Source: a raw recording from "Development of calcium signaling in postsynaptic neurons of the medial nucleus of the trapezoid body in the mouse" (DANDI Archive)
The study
MNTB neurons are glycinergic relay cells of the auditory brainstem, each driven by a giant glutamatergic synapse, the calyx of Held. Calcium was imaged in brainstem slices from mice aged one day to three weeks, spanning hearing onset (about day 12), while receptor agonists or trains of electrical stimuli were given. The collection was made to ask how calcium signaling through transmitter receptors changes with age.

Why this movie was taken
It is one of many recordings, not selected for what it shows, from a male at postnatal day 14. Electrical stimulation at 50 and 100 Hz was given; the times and order are not stored. Widefield GCaMP fluorescence, brighter when calcium rises. Left: fluorescence at fixed contrast, not corrected for bleaching. Right: dF/F against each pixel's running 40 s median, linear trend removed, from -0.8% (black) to +2.5% (white), dark grey being no change; slow or sustained changes may be lost. Paired light and dark edges suggest tissue movement; horizontal bands or uniform shifts may be optical. No motion correction. 97 frames, every second raw frame, about 2 s apart, 0 to 192.2 s; pixels binned 4x4. Scale not recorded; the view may be rotated or mirrored.

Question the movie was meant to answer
Does fluorescence change during the recording in a way that could reflect calcium responses to stimulation, and if so where and when?

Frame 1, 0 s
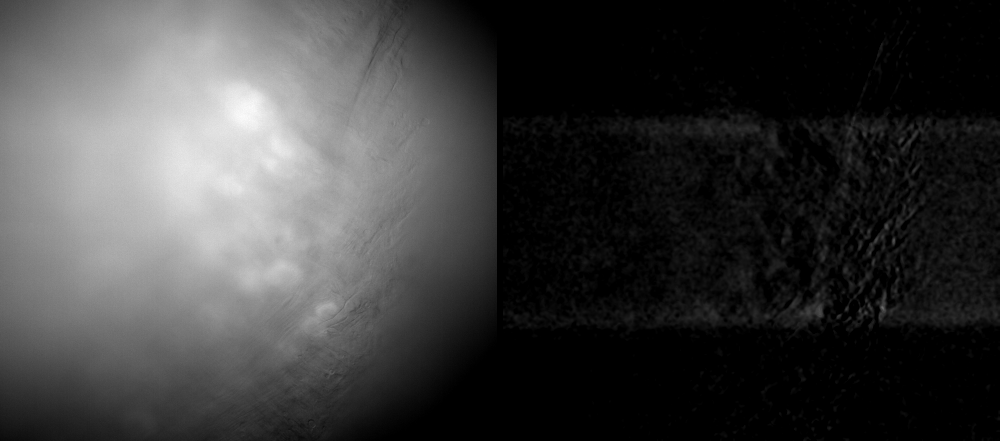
The MNTB principal neurons in this slice are glycinergic relay cells, each normally driven by one calyx of Held that wraps its soma and releases enough glutamate for nearly every presynaptic spike to fire the cell. In such neurons, a stimulus train can raise calcium through voltage-gated channels opened by the spikes and through glutamate receptors, NMDA and metabotropic types included; buffers, pumps and exchangers then clear it. At P14, about two days after hearing onset, calyces in other work follow high rates well and NMDA receptor input is shrinking, so 50 and 100 Hz trains probe how much postsynaptic calcium entry the maturing synapse still produces.

At the start, GCaMP labels a diffuse patch of tissue with several brighter, blurred spots along its edge, probably out-of-focus somata or small groups of them. The streaked tissue beside them is probably fibre-rich neuropil or slice surface. Spot brightness alone mixes indicator expression, depth and resting calcium. No spot rises above its running baseline here: the dF/F band crosses cells and background alike with straight edges, so it is optical, and the dark surround is a field-wide offset. The neurons therefore show no detectable calcium response yet, though this offset could hide a small one.

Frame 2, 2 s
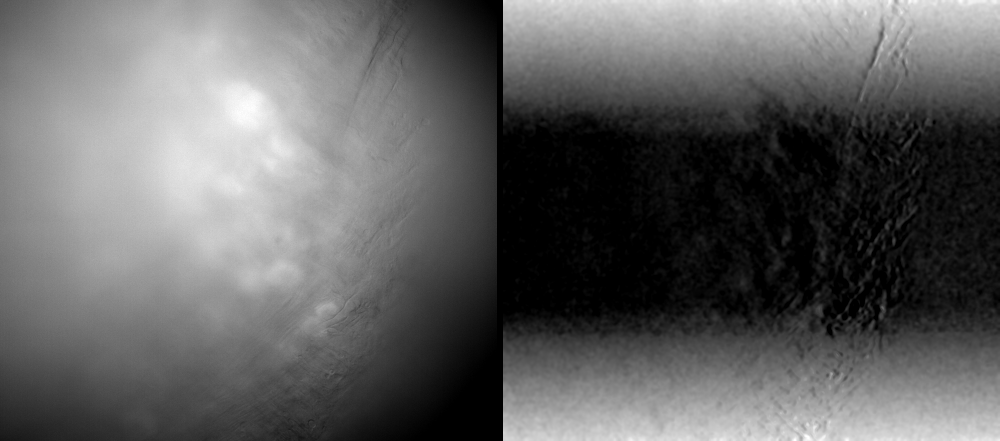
The neurons still show no calcium response that can be told from background. The regions above and below the central strip jump from below to well above baseline within 2 s, but the rise spans labelled tissue and the dim surround alike, in straight bands. Calcium entering through synaptically driven spikes should instead follow the outlines of GCaMP-expressing somata and their processes, strongest in cells whose calyx inputs were recruited. Uneven illumination or camera readout is the likelier cause.

The bright somata-like spots keep their shape and relative brightness, and none stands out from its neighbours in dF/F. Most lie in the strip that remains below baseline, where a small transient could be clipped to black, so this is a lack of detection rather than proof of silence. The fibre-rich tissue keeps nearly the same paired light and dark edges, which suggests that it sits slightly displaced from its later median position, with no sign of activity in axons.

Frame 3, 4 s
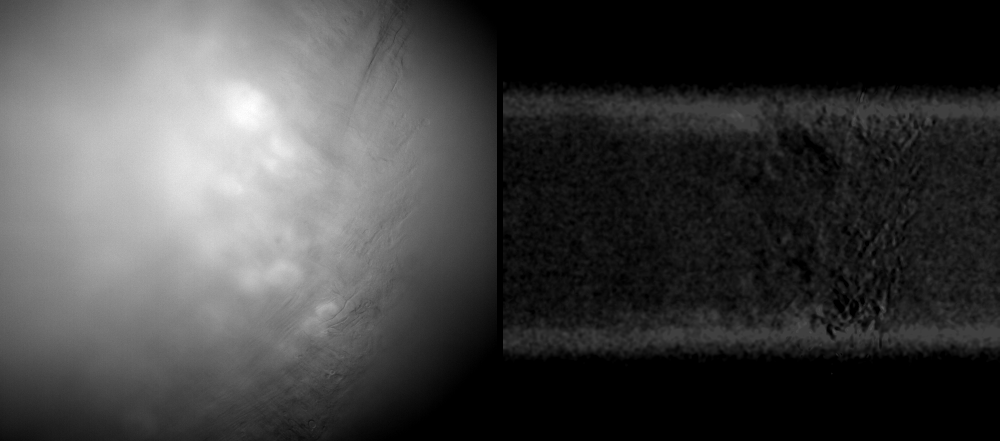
The MNTB neurons still show no calcium rise, and this frame tests most of them slightly better. The strip holding most of the soma-like spots has lifted only a little from the display floor, to about half a percent below baseline, but a transient of about 1% confined to a cell should still stand out, and no spot rises above its surroundings. Smaller, or faster events that fell between samples, could still be missed.

The tissue above and below the strip has swung from well above baseline to below the display floor, along with the unlabelled surround. Calcium clearance by pumps and exchangers would dim only cells that had first loaded calcium, so this reversal supports the earlier optical reading.

The fibre-rich tissue keeps its paired edges, but they are fainter along much of its length and strongest at its lower end. The slice is probably settling slightly toward its later position, which gives no evidence of axonal activity.

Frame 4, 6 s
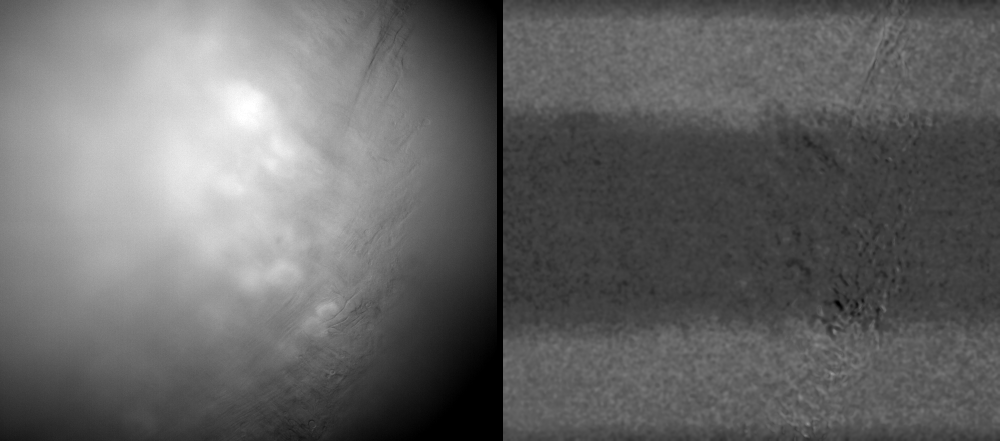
The MNTB neurons still show no calcium rise, and this is the clearest test so far: the strip holding most of the soma-like spots now sits close to baseline, with nothing clipped, yet no cell-shaped area brightens. A train that loaded many principal neurons should leave patches matching their somata, unless the response was small, blurred by depth, or over between samples.

The tissue above and below has swung back to roughly half a percent above baseline, together with the unlabelled surround. Neurons cannot produce such a shared, straight-edged reversal, so the optical reading holds.

Small dark patches persist beside the soma-like spots, most clearly at the lowest one near the fibre-rich tissue. These cells could have slightly lower calcium now than later in the baseline window, but the adjoining light edges and fine paired streaks along the fibres make a small tissue displacement more likely.

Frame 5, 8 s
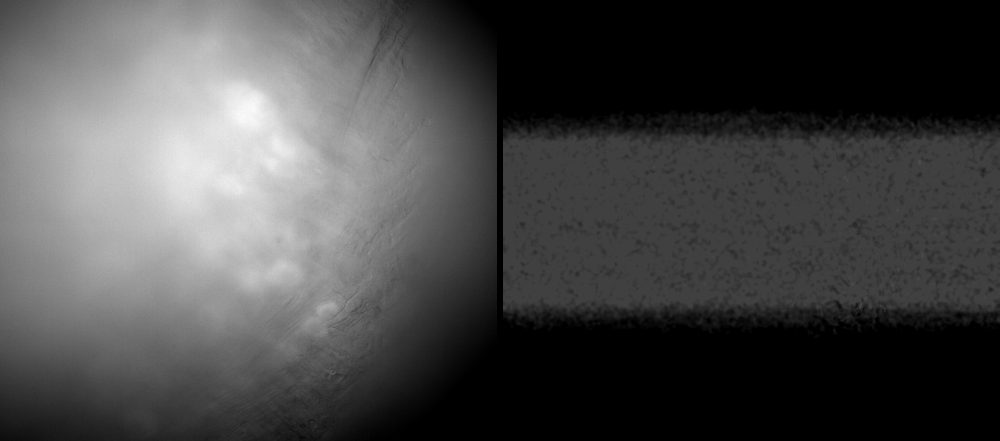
The MNTB neurons in the central strip show no calcium rise: dF/F there is almost flat at baseline, with only scattered dark flecks that do not follow the soma-like spots. This is weaker evidence than it looks. So many pixels sit at the same baseline value that this frame probably supplies much of their running median, which could absorb a small rise. A large transient confined to a few cells should still have stood out.

The uppermost bright spot, and partly the lowest one near the fibres, now lie where dF/F falls below the display floor, so those cells go untested. That dimming again includes the unlabelled surround, which fits lighting or readout rather than calcium clearance.

The dark patches beside the somata and most fibre edges have nearly vanished. The tissue may be near its median position, or the match to baseline may simply cancel them; either way, this is no sign of calcium recovering in those cells.

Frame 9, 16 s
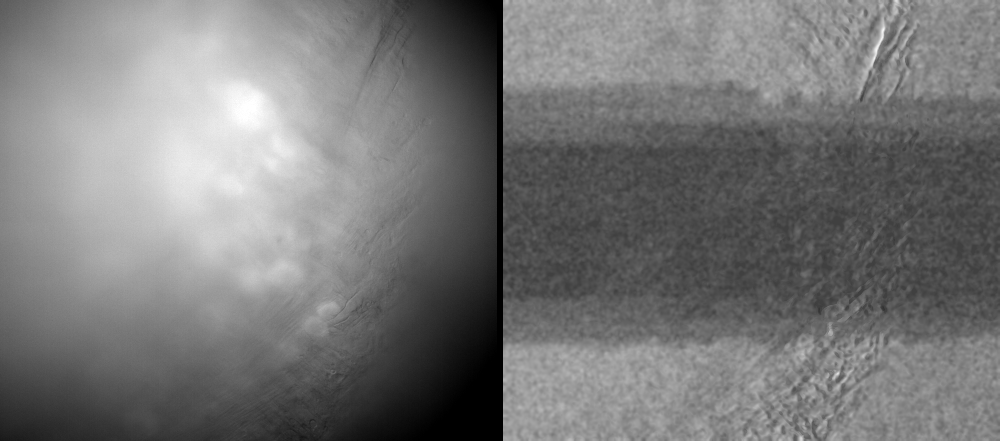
The MNTB neurons still show no convincing calcium rise. By 16 s the central strip is only a few tenths of a percent above baseline, and its soma-like spots do not separate from the tissue between them. The surrounding regions stay dark to 14 s, then jump to roughly 1% above baseline by 16 s together with the unlabelled surround, so lighting or readout still explains them better than recruited cells.

One local feature deserves caution: from 12 s the band edge becomes irregular beside the uppermost bright spot, with a small lighter patch along the spot's flank at 16 s. A weak response there is possible, but a bright soma shifting slightly would do the same.

The slice drifts toward the fibres until about 12 s and then holds nearly still. Paired edges are faint at 10 s and return from 12 s, sharpest at 16 s along the upper fibre bundle, because the tissue now sits to one side of its median position. Axonal calcium would not require the adjoining dark edges.

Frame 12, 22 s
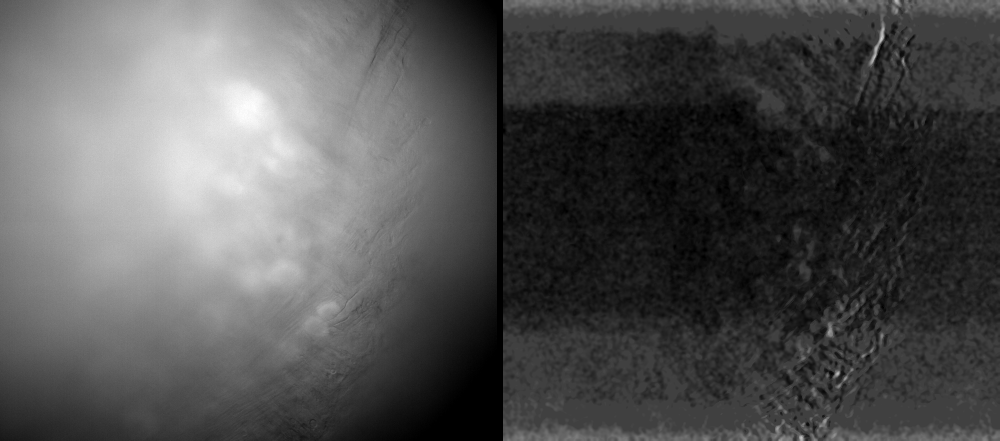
The MNTB neurons still give no secure sign of calcium entry, although local brightening now reaches beyond the uppermost soma-like spot. The light patch on that spot's fibre-facing flank persists from 16 to 22 s, and by 20 s a fainter streak runs from it toward the next spots. At 22 s small patches also lie near the lower somata, standing out by a few tenths of a percent mainly because the tissue around them has darkened.

A train that loaded several principal cells could produce such patches, but calcium should brighten whole somata, rise quickly and then decay. Here the clearest patch covers one flank, with darker tissue on the opposite side, and changes little over 6 s. The slice had already drifted toward the fibres and now stays nearly still, so a bright site resting slightly off its median position explains both the flank and its steadiness. That weakens the possible response raised at 16 s, though a small one could be mixed in.

The abrupt dimming at 22 s includes unlabelled surround, so it is optical rather than calcium clearance.

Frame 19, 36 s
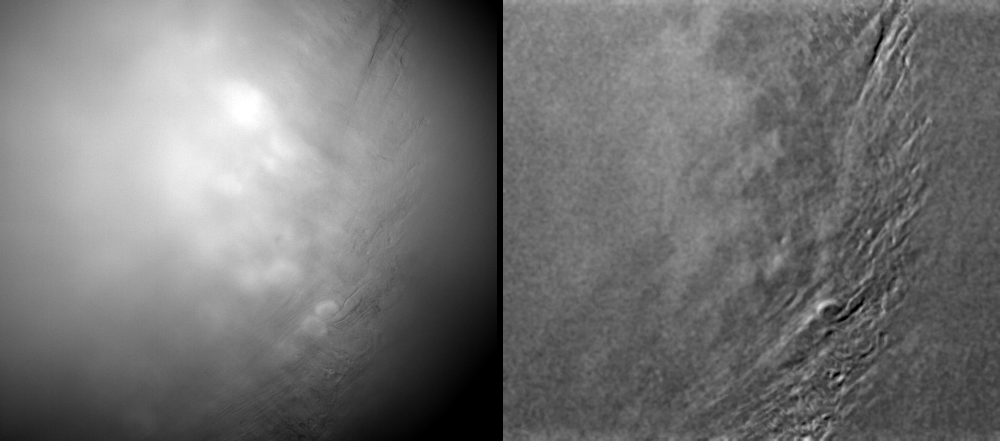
The labelled MNTB tissue now shows the first brightening that follows tissue rather than bands, a tentative candidate for calcium entry. Through 28 s the neurons stay near baseline. By 32 s a faint patch lies near the lower somata, and by 34 to 36 s a diffuse rise covers the labelled area, about 0.4% above the unlabelled surround at 36 s, with patches along the soma row. A train recruiting many calyces could do this, with out-of-focus principal cells and processes blurring the signal.

The slice also moved. Between 28 and 32 s the upper spot's flank patch disappears, and between 32 and 36 s the lower somata jump away from the fibres by roughly a twentieth of a soma's width; the upper fibre edge reverses from light to dark. This strengthens the displacement reading of the earlier flank patches, and a shift in position or focus could produce part or all of the new rise. Decay while the tissue stays put would favour calcium. The whole-field dimming at 30 s, which leaves every cell untested, and the dark bands at 32 and 34 s cross the surround and remain optical.

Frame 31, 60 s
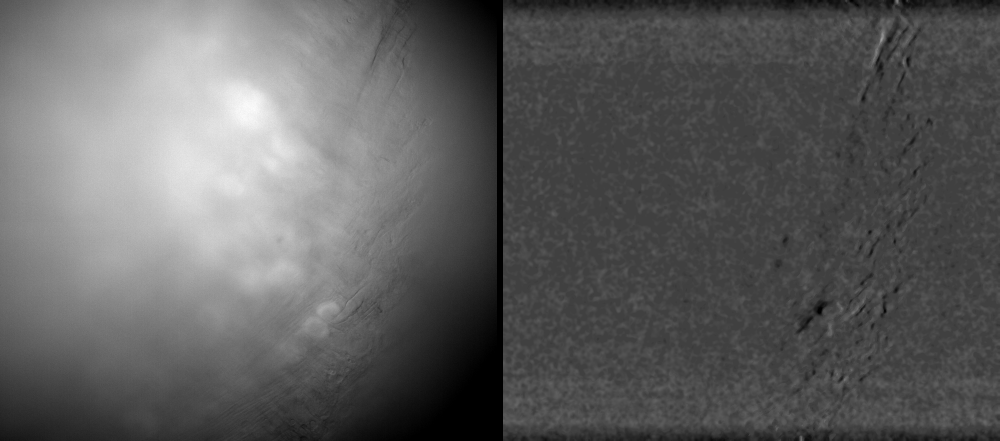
The MNTB neurons show their most cell-like brightening so far, but slice movement remains the better explanation for the soma-shaped patches. The diffuse rise over labelled tissue fades first, from about 0.4% above the surround at 36 s to 0.2% at 38 s and 0.1% by 42 s, while the fibre edges keep their strength. That early fading leaves a small calcium response at 36 s possible, although the rise began together with a slice shift.

By 44 s rounded light patches line the soma row, with dark gaps between them, and the two lowest somata gain bright outlines. A train loading principal cells could light whole somata like this. However, the fibre texture rearranges and the slice shifts again at the same moment, and the lower somata look sharper, so a change in depth or position probably altered how the cells were focused. The patches weaken through 48 and 52 s as fibre contrast also falls, so they do not show the clean decay that would favour calcium.

The flatness at 56 and 60 s is poor evidence of recovery, since these frames lie at the running median; the dark patch by the lowest soma probably reflects residual displacement.

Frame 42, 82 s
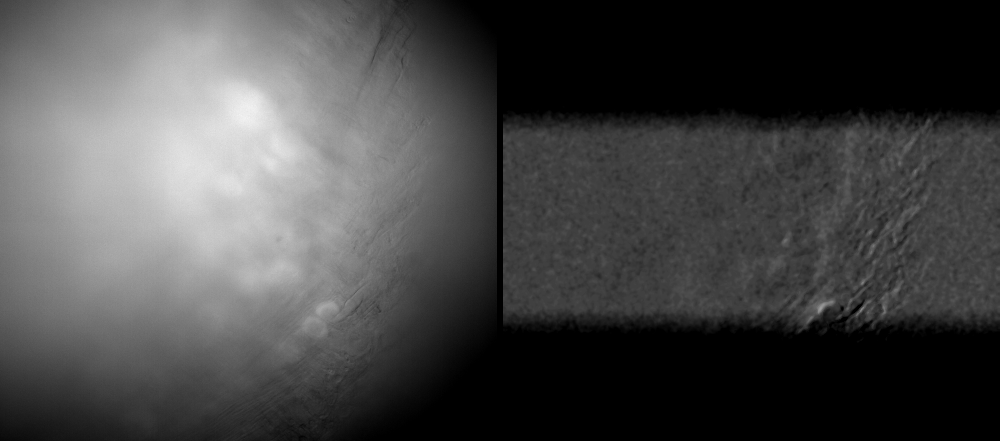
The MNTB neurons give one brief, weak candidate for calcium entry in this interval, but an optical or focus change explains it at least as well. At 64 s patches of the soma row look slightly darker than their surroundings; by 68 s faint light patches mark the uppermost spot and a few sites below it, and by 72 s they are gone. A short train that loaded several principal cells could produce a transient this brief. However, the clearest mark lies on the uppermost spot's flank and reaches only about 0.15% above its neighbours, and the whole field, unlabelled surround included, dims by about half a percent at 68 s. The slice holds its lateral position, so a slight focus or lighting change is likelier than a shift.

From 74 to 82 s the lowest soma gains a bright rim where it was dark at 60 to 64 s, with dark edges alongside. Calcium should fill the soma, so this reversal points to renewed displacement, away from the fibres. The uppermost spot is clipped at 82 s and goes untested.

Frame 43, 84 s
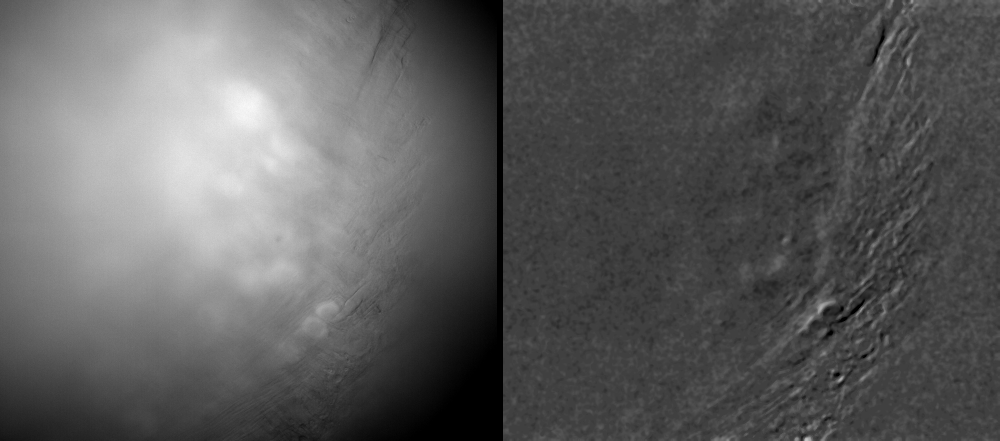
The MNTB neurons still show no clear calcium rise, and for the first time since the bands returned, every soma-like spot can be tested. The regions above and below the strip come back to near baseline within 2 s, labelled tissue and unlabelled surround alike, so this is optical recovery rather than cells loading calcium. The uppermost spot, clipped at 82 s, is now close to baseline with slightly darker tissue beside it, so no sizeable response was in progress there.

Two faint light patches lie among the lower somata, but both were already there at 82 s with similar strength. A slow calcium elevation in those cells is possible. However, the lowest soma keeps its bright rim and adjoining dark edge, and paired edges now show along the whole fibre bundle, including its uncovered upper end. The slice therefore remains displaced from its median position, which probably explains the patches too.

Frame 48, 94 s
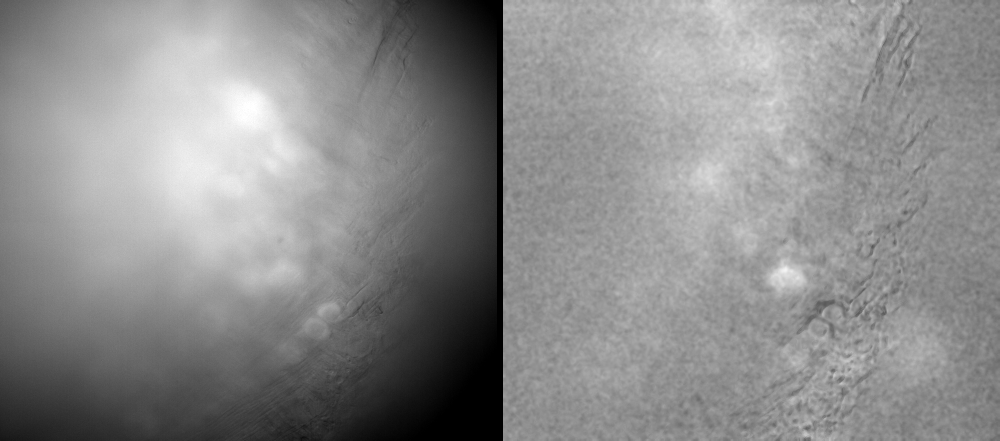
The MNTB neurons now give the strongest candidate yet for calcium entry. One blurred soma-like spot, just above the lowest pair of somata, is no brighter than its surroundings through 90 s, lights up as a compact patch by 92 s, and by 94 s stands about 0.8% above nearby tissue. It brightens as a filled shape without an opposing dark edge. The slice had shifted between 86 and 90 s, but moves little more while the patch grows and fibre texture barely changes, so displacement explains it less well than earlier patches. A stimulus train that recruited this cell's calyx, with spikes opening voltage-gated calcium channels, could load its soma this way; without stimulus times, that remains a guess.

The wider MNTB joins in by 94 s: labelled tissue, which was no brighter than the surround at 92 s, now exceeds it by about half a percent, with broader glows in it and beyond the fibres. Many deeper cells and processes may be loading calcium out of focus. The rise of roughly 1% shared with the surround may be part lighting, part scattered fluorescence. The lowest pair shows dark rims without filling, so no clear response there. Decay of the patch would strengthen the calcium reading.

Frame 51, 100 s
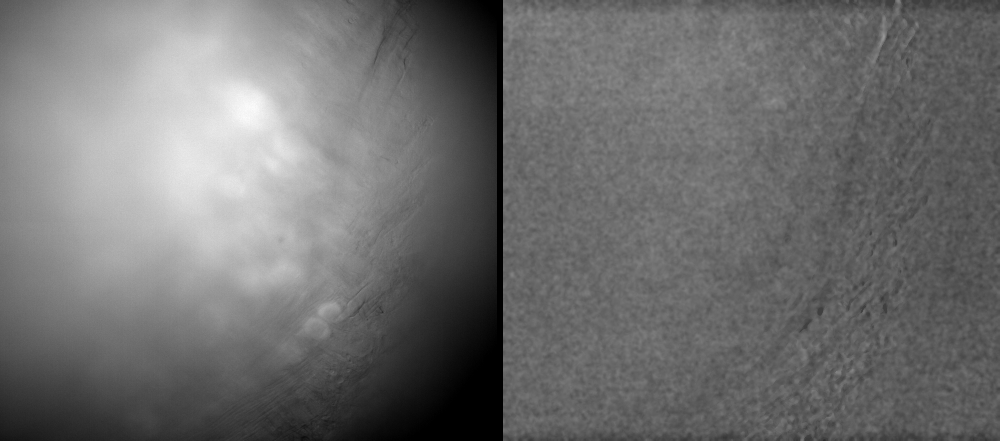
The MNTB neurons now show the rise and fall expected of a calcium transient. The soma just above the lowest pair is still filled but weaker at 96 s, and by 98 s it matches its surroundings. Meanwhile, other labelled sites strengthen at 96 s: the row below the uppermost spot, including one rounded cell-like patch, and a compact spot below the lowest pair. These patches also vanish by 98 s, with nothing clipped. The diffuse glow of the labelled tissue lasts longer, about 0.65% above the surround at 96 s, 0.45% at 98 s and 0.3% at 100 s. This suits extrusion and buffering of a brief load, slowed by the indicator's own decay; the calcium pump PMCA2 is present in MNTB somata [PMC5304411].

The staggered peaks and a glow confined to labelled tissue argue against one uniform brightness change. The slice only creeps on in one direction, without reversing as the patches come and go, so movement fits poorly. Two other recordings in this dataset, over the same stretch of acquisition, also change abruptly between about 92 and 98 s, one with brightening tissue and the other with a slice jerk. A timed stimulus is therefore probable, although none is recorded.

The surround dims too, so part of the field-wide fall may be optical.

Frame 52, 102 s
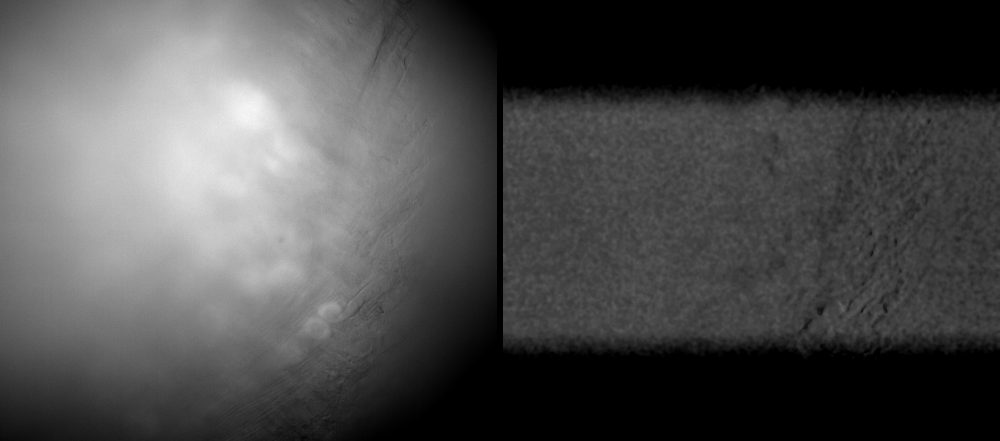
The MNTB neurons show no new calcium rise, and the labelled tissue is losing the last of the 92 to 96 s event. The soma just above the lowest pair and the row below the uppermost spot both lie in the central strip, which has dropped from about half a percent above baseline to near it without clipping, and neither stands out as bright. Somatic calcium has therefore fallen below detection, while a faint diffuse excess of roughly 0.15% over the surround remains in labelled tissue, as a slow indicator tail would leave.

A small, slightly darker patch now lies in the row below the uppermost spot. Calcium falling below its resting level there is possible, but dark edges also strengthen along the fibres and beside the lowest pair, so slight displacement is likelier.

The abrupt darkening above and below the strip includes unlabelled surround and is optical. It reaches close to the uppermost spot, whose faint patch at 100 s cannot be followed reliably, and hides labelled tissue below the lowest pair.

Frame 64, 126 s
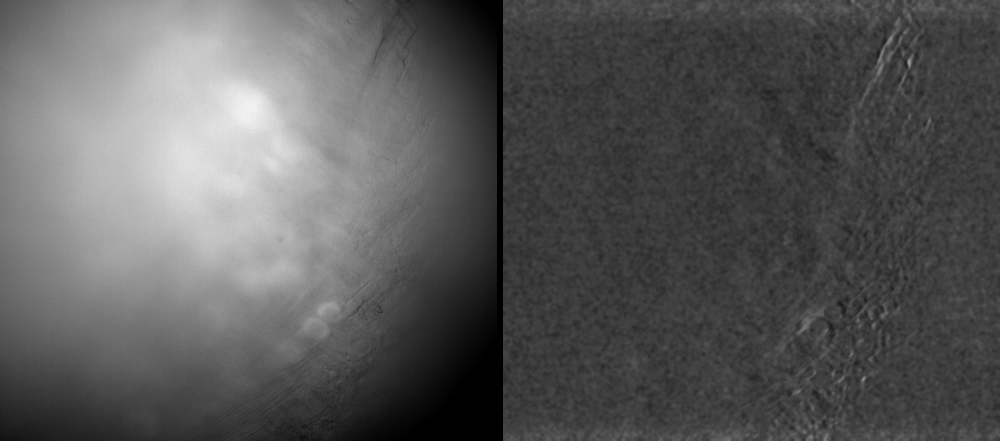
The MNTB neurons produce no second event like the one at 92 to 96 s. With the bands gone from 104 to 118 s, the labelled tissue can be tested almost completely, including the uppermost spot and the sites below the lowest pair, and no soma fills in. The diffuse excess over labelled tissue fades smoothly, from about 0.15% above the surround at 104 s to a few hundredths by 110 s, completing a decay of roughly 15 s that suits a calcium indicator better than a lighting step. The flatness at 114 s is weaker evidence, because that frame lies close to the running median. The dimming at 118 s spans cells and surround alike, so it is optical, as are the bands at 120 and 124 s, which hide the uppermost spot and the lower tissue.

The slice probably shifts again from 118 s. A dark fleck beside the lowest pair at 106 s gives way to a light flank by 122 s, and by 126 s one of these somata is outlined by a rim without filling, while the upper fibre edges sharpen. Calcium should brighten the cell interior. The row below the uppermost spot darkens faintly from 124 s; a fall in resting calcium is possible, but movement or defocus is likelier.

